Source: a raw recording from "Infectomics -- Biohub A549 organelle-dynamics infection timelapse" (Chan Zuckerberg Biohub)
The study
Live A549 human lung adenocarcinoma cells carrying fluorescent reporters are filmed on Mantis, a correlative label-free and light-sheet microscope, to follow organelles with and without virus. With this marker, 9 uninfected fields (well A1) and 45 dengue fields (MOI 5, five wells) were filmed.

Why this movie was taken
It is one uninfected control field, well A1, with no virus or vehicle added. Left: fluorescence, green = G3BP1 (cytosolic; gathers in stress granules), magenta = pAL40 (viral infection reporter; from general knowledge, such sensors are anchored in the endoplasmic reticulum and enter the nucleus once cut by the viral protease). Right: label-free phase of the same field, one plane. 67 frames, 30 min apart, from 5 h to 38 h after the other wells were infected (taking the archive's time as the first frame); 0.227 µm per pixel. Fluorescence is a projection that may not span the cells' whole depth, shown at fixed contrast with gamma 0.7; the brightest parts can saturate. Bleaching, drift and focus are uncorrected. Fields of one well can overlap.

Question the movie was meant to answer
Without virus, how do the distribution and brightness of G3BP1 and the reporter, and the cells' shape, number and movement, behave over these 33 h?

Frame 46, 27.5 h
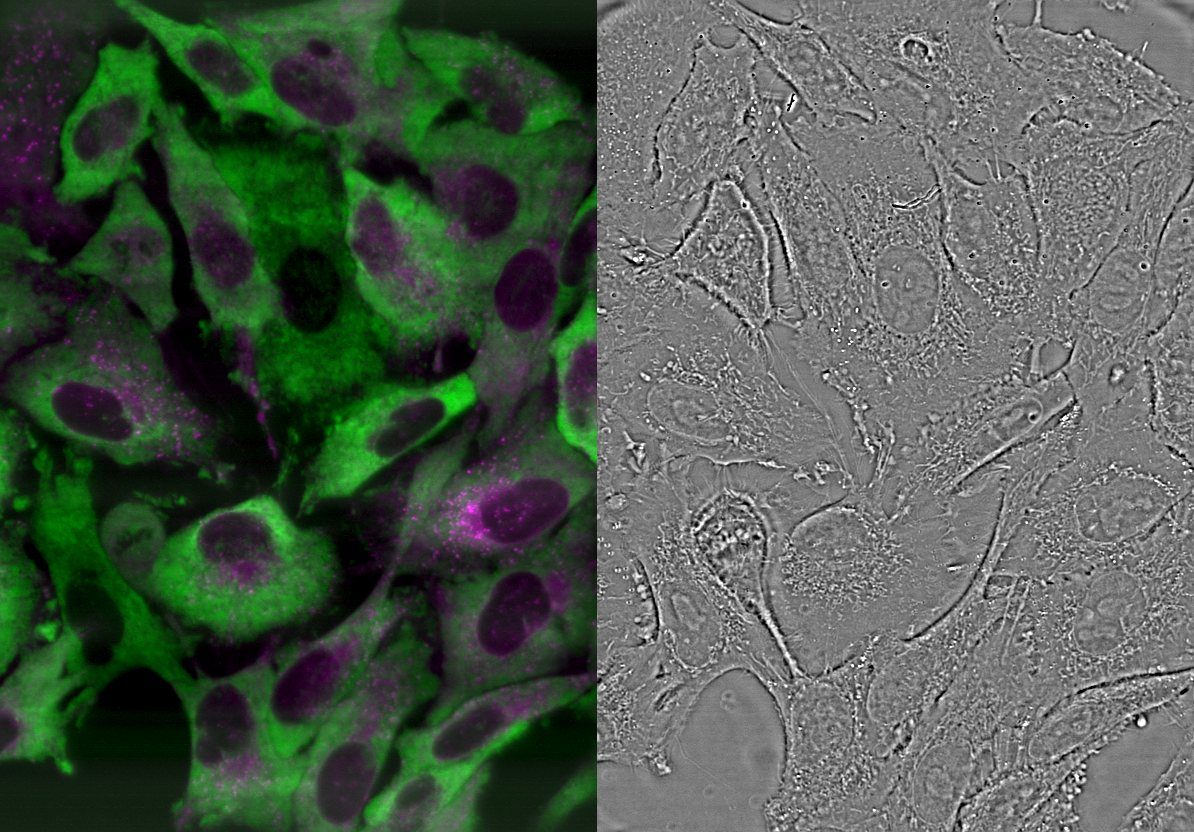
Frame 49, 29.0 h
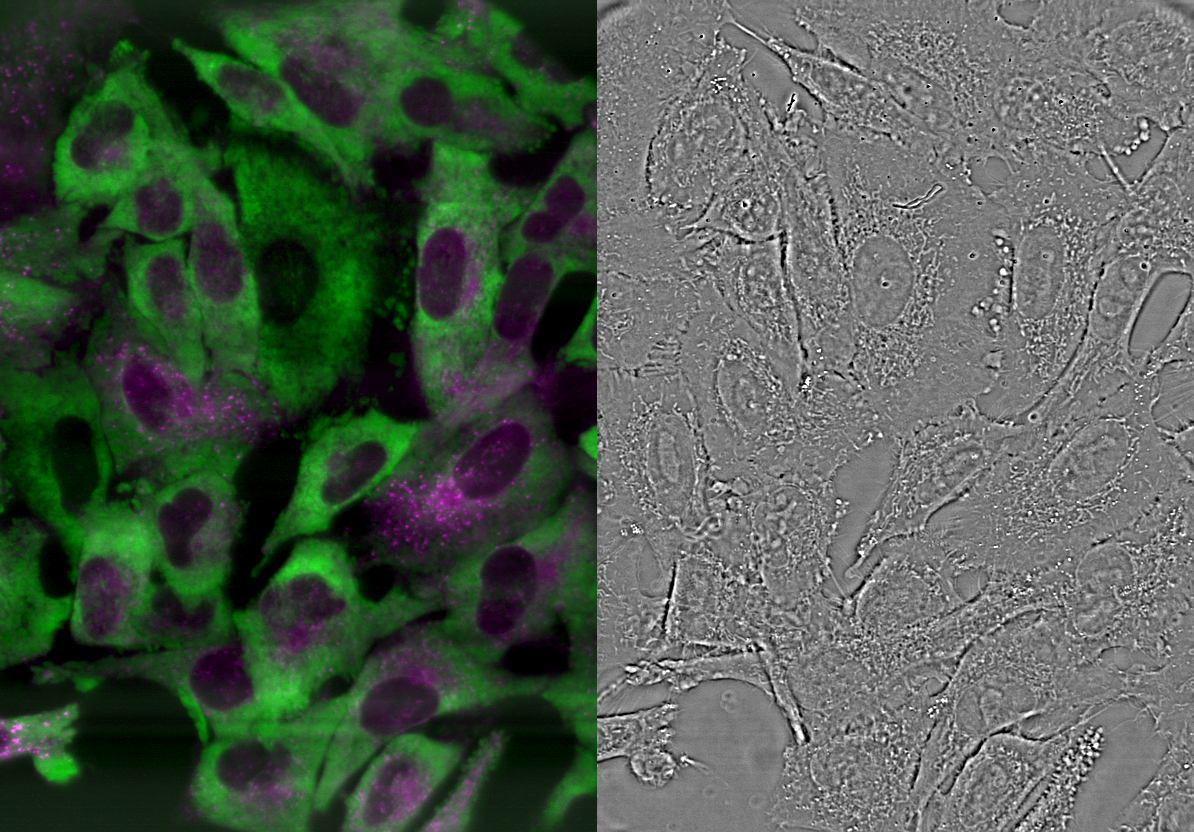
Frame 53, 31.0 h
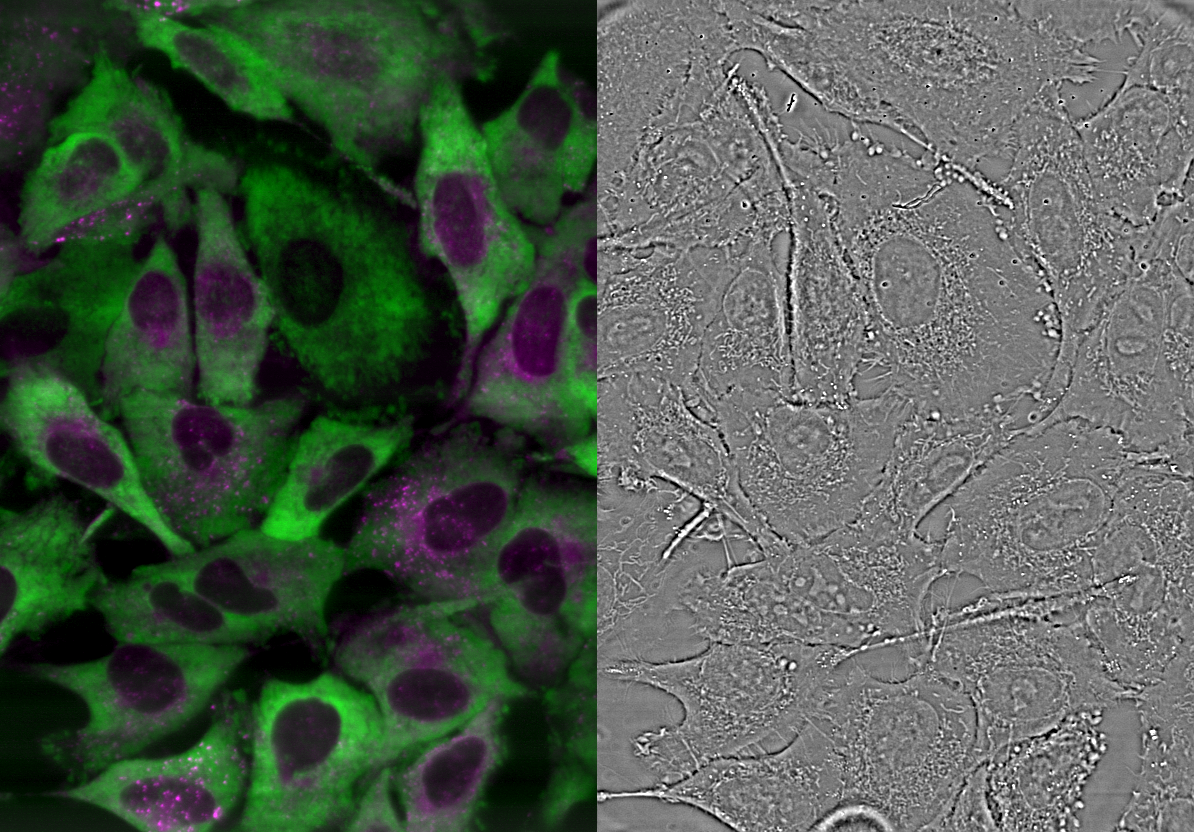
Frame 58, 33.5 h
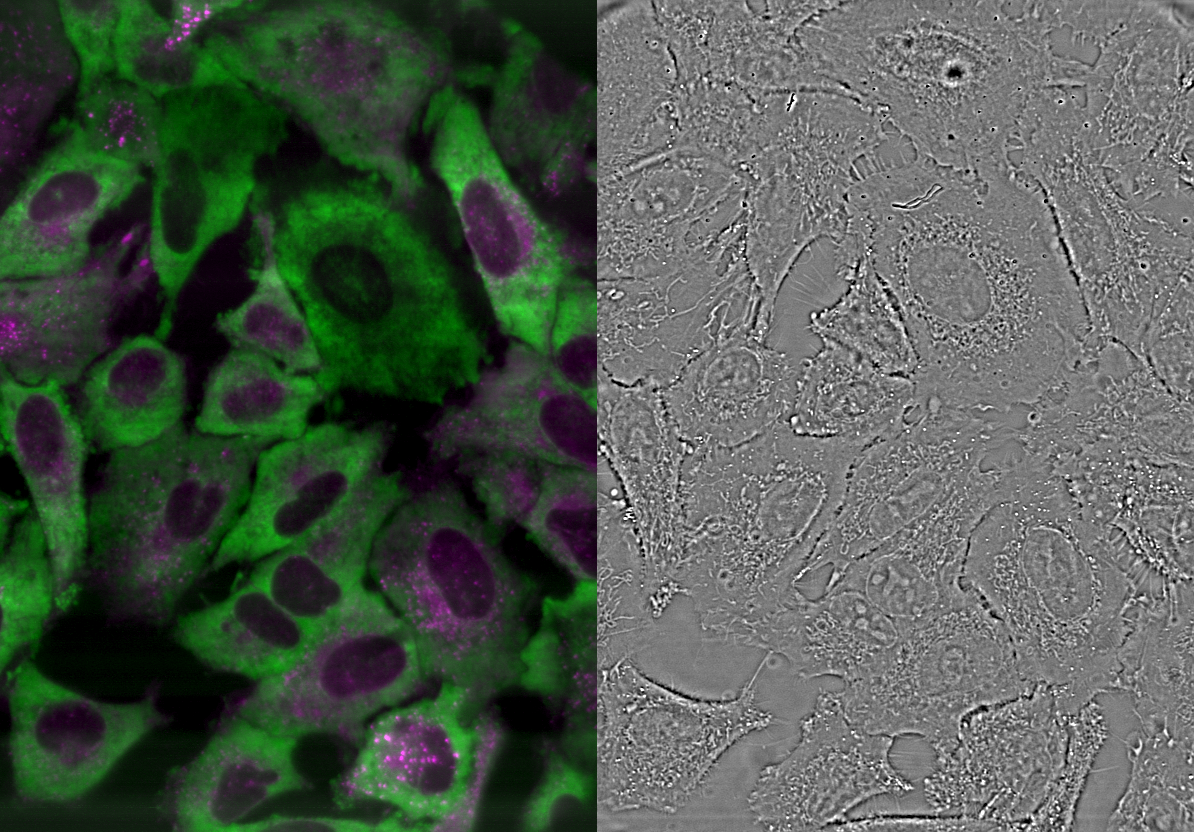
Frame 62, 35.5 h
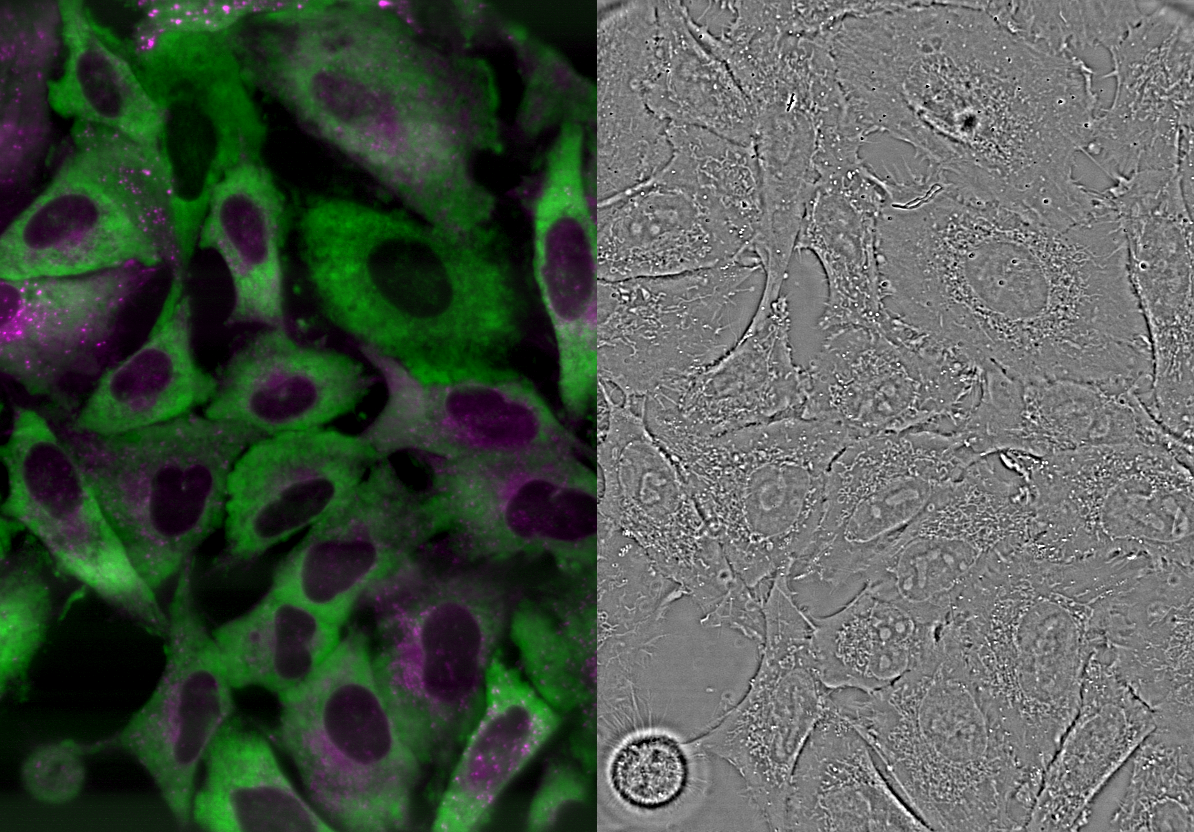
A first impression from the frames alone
Nuclei of new daughters look less clear of reporter and G3BP1 than older nuclei. Seen: the nuclear area of the triangular cell is already blurred with reporter and G3BP1 at 27.5 h, and its compact daughter nuclei hold diffuse reporter and some G3BP1 at 28.5–29 h. The other mother shows diffuse nuclear reporter at 31 h, and its daughters do again at 33–34 h. Neighbouring interphase nuclei look clearer. Known: proteins released into the mitotic cytoplasm can be trapped when the envelope reseals, whereas an intact ER-anchored protein should not fill the nucleoplasm. Inference: a small pool of soluble or spontaneously cut reporter may exist and be trapped at mitosis, giving a short virus-free window that a nuclear threshold could score as infected. Thick, rounded young daughters with overlying cytoplasm could look the same.

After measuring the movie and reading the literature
Newborn cells' nuclei can look less empty
In all 10 scored divisions of uninfected cells, daughter nuclei just after division looked on average at least slightly fuller of the virus reporter than the mother's nucleus had, but these flattened images cannot tell protein inside the nucleus from cytoplasm and membrane above and below it.

The deciding test could not be run: single planes through young nuclei. These are projections, and the projection could produce the appearance. No cleavage-dead reporter or blot exists here either, so the cause is untested.

What is seen. The triangular cell enters mitosis at frame 46 and has two daughters at 48; the narrow cell rounds at 54 and has two by 56. All four daughters have reporter ratios at or above the 88th percentile of area-matched nuclei in their first scored frame. The narrow cell's upper daughter is clearly raised in only one of three frames. Its mother's diffuse reporter at 31 h precedes mitosis.

Across ten divisions in four uninfected fields of one well, the nuclear-to-ring ratio in the first daughter frame exceeds the mother's in ten of ten for reporter (0.82 to 1.17) and nine of ten for G3BP1 (0.19 to 0.30). Three reporter rises are only about 0.05; absolute nuclear reporter rises in nine of ten but p=0.08; five of sixteen daughters lie within the ordinary range. That the rise is brief is not shown: at 1.5 h or later reporter is still above the mother in five of seven events, and the fall is not significant (five of six, p=0.16). One daughter stays raised about 5 h after division though its G3BP1 cleared within 2 h.

What is inferred. Geometry is the likelier cause, about 55%. Daughter nuclei have about a third of the mother's area in thick, rounded cells; G3BP1 rises too; reporter and G3BP1 ratios vary together across nuclei (Spearman 0.32). In one division the reporter cluster overlies the mother's nucleus before rounding, and daughters' nuclei are dark beside a cluster 30 min after looking filled. Against it, reporter ratio does not depend on nuclear area, and reporter rises beyond G3BP1 with wide rings and with a multiplicative correction. The simple difference with tight rings is six of ten, p=0.13. Trapped reporter, the reader's idea, is kept at about 10%.

For users of such sensors: infected nuclei after 16 h have a median ratio of 4.8, yet 6 of 17 young daughters exceed the infected tenth percentile of 1.42, so a low threshold on a projection might score some newborn uninfected cells. The nearest paper opened saw no translocation in mock cells and normalised to an ER marker (PMC9640912). What is new is the count in these fields; loss and rebuilding of the nuclear barrier at mitosis is known.

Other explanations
1. Soluble protein enclosed when the envelope reseals, then cleared (about 20% as a material part; untested). For: both channels, right time. Against: geometry predicts the same, no z planes, first frame can be up to 30 min late, and the later fall is not significant (p=0.16).

2. A soluble or spontaneously cut reporter pool trapped at mitosis, the reader's idea (about 10%; needs a cleavage-dead reporter, a blot and single planes, none available). For: the excess over G3BP1 with wide rings and the multiplicative correction; one daughter raised for about 5 h. Against: the simple excess holds in only 6/10 with tight rings (p=0.13). A cut fragment with a nuclear localisation signal should stay nuclear before and after division; whether pAL40 has one is unknown. A small one without it should equilibrate in minutes (established knowledge).

3. Ring contamination by neighbours or a poor mask (about 10% as the whole explanation). For: two extreme ratios (main frame 47, 2.0; other4 frame 22, 2.9) have reporter-poor neighbours and drop to 1.45 and 1.61 with a 1-4 px ring. Against: the paired rise remains 10/10 with that ring.

4. Saturation, bleaching or display (under 5%): ratios are within one frame, highest nuclear median 0.46 of full scale, and clear nuclei are present in the same frames.

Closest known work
Nearest opened: PMC9640912 (selected passages). FlavER, an ER-anchored dengue protease reporter with NLS, filmed every 20 min in U2OS. Same: kind of reporter, live imaging, mock controls (n=12 mock cells). Differs: reports no nuclear translocation in mock cells; passages read do not discuss mitosis; it divides nuclear reporter by an ER marker, which should largely cancel overlying ER. Left as new: only the count here, that raw reporter N/C rises after 10/10 scored divisions in uninfected A549 cells; the cause is open.

PMC12336820 (opened, selected passages): same reporter family in a cleavage study; cut GFP-NLS goes to the nucleus, uncut stays at ER. Nothing on division in the passages read.

PMC7289584 (opened, selected passages): review of envelope breakdown and reassembly; compartments are lost at mitosis and the envelope joins the ER, then reforms. Framework only.

PMC8776997 (not opened, search summary): plasmid DNA enters the nucleus as the envelope reforms at telophase. Same principle, different cargo.

PMC10127671 (not opened, search summary): HBV capsids leave the nucleus through cell division. Same principle in reverse.

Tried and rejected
- First automatic nucleus segmentation picked gaps and fragments; scoring was revised but still includes some; event masks were chosen by eye, ten by hand-drawn ellipse.
- Nuclear area alone as the cause of the reporter rise: not supported (Spearman -0.01).
- A universal short window: not supported. Later reporter is still above the mother in 5/7 events and the fall from the first frame is not significant (5/6, p=0.16); one daughter is raised about 5 h; 5 of 16 matched daughters are within the ordinary range.
- A fall in every daughter: other4 frame 5, second daughter, rises to 1.14 at 3 h.
- Automatic tracking of daughters lost cells; replaced by located positions.
- A rounding cell in other3 (frame 55 on), with no division seen in the crop, was not counted.
- Eight literature searches found no report of mitotic nuclear signal with this type of sensor.

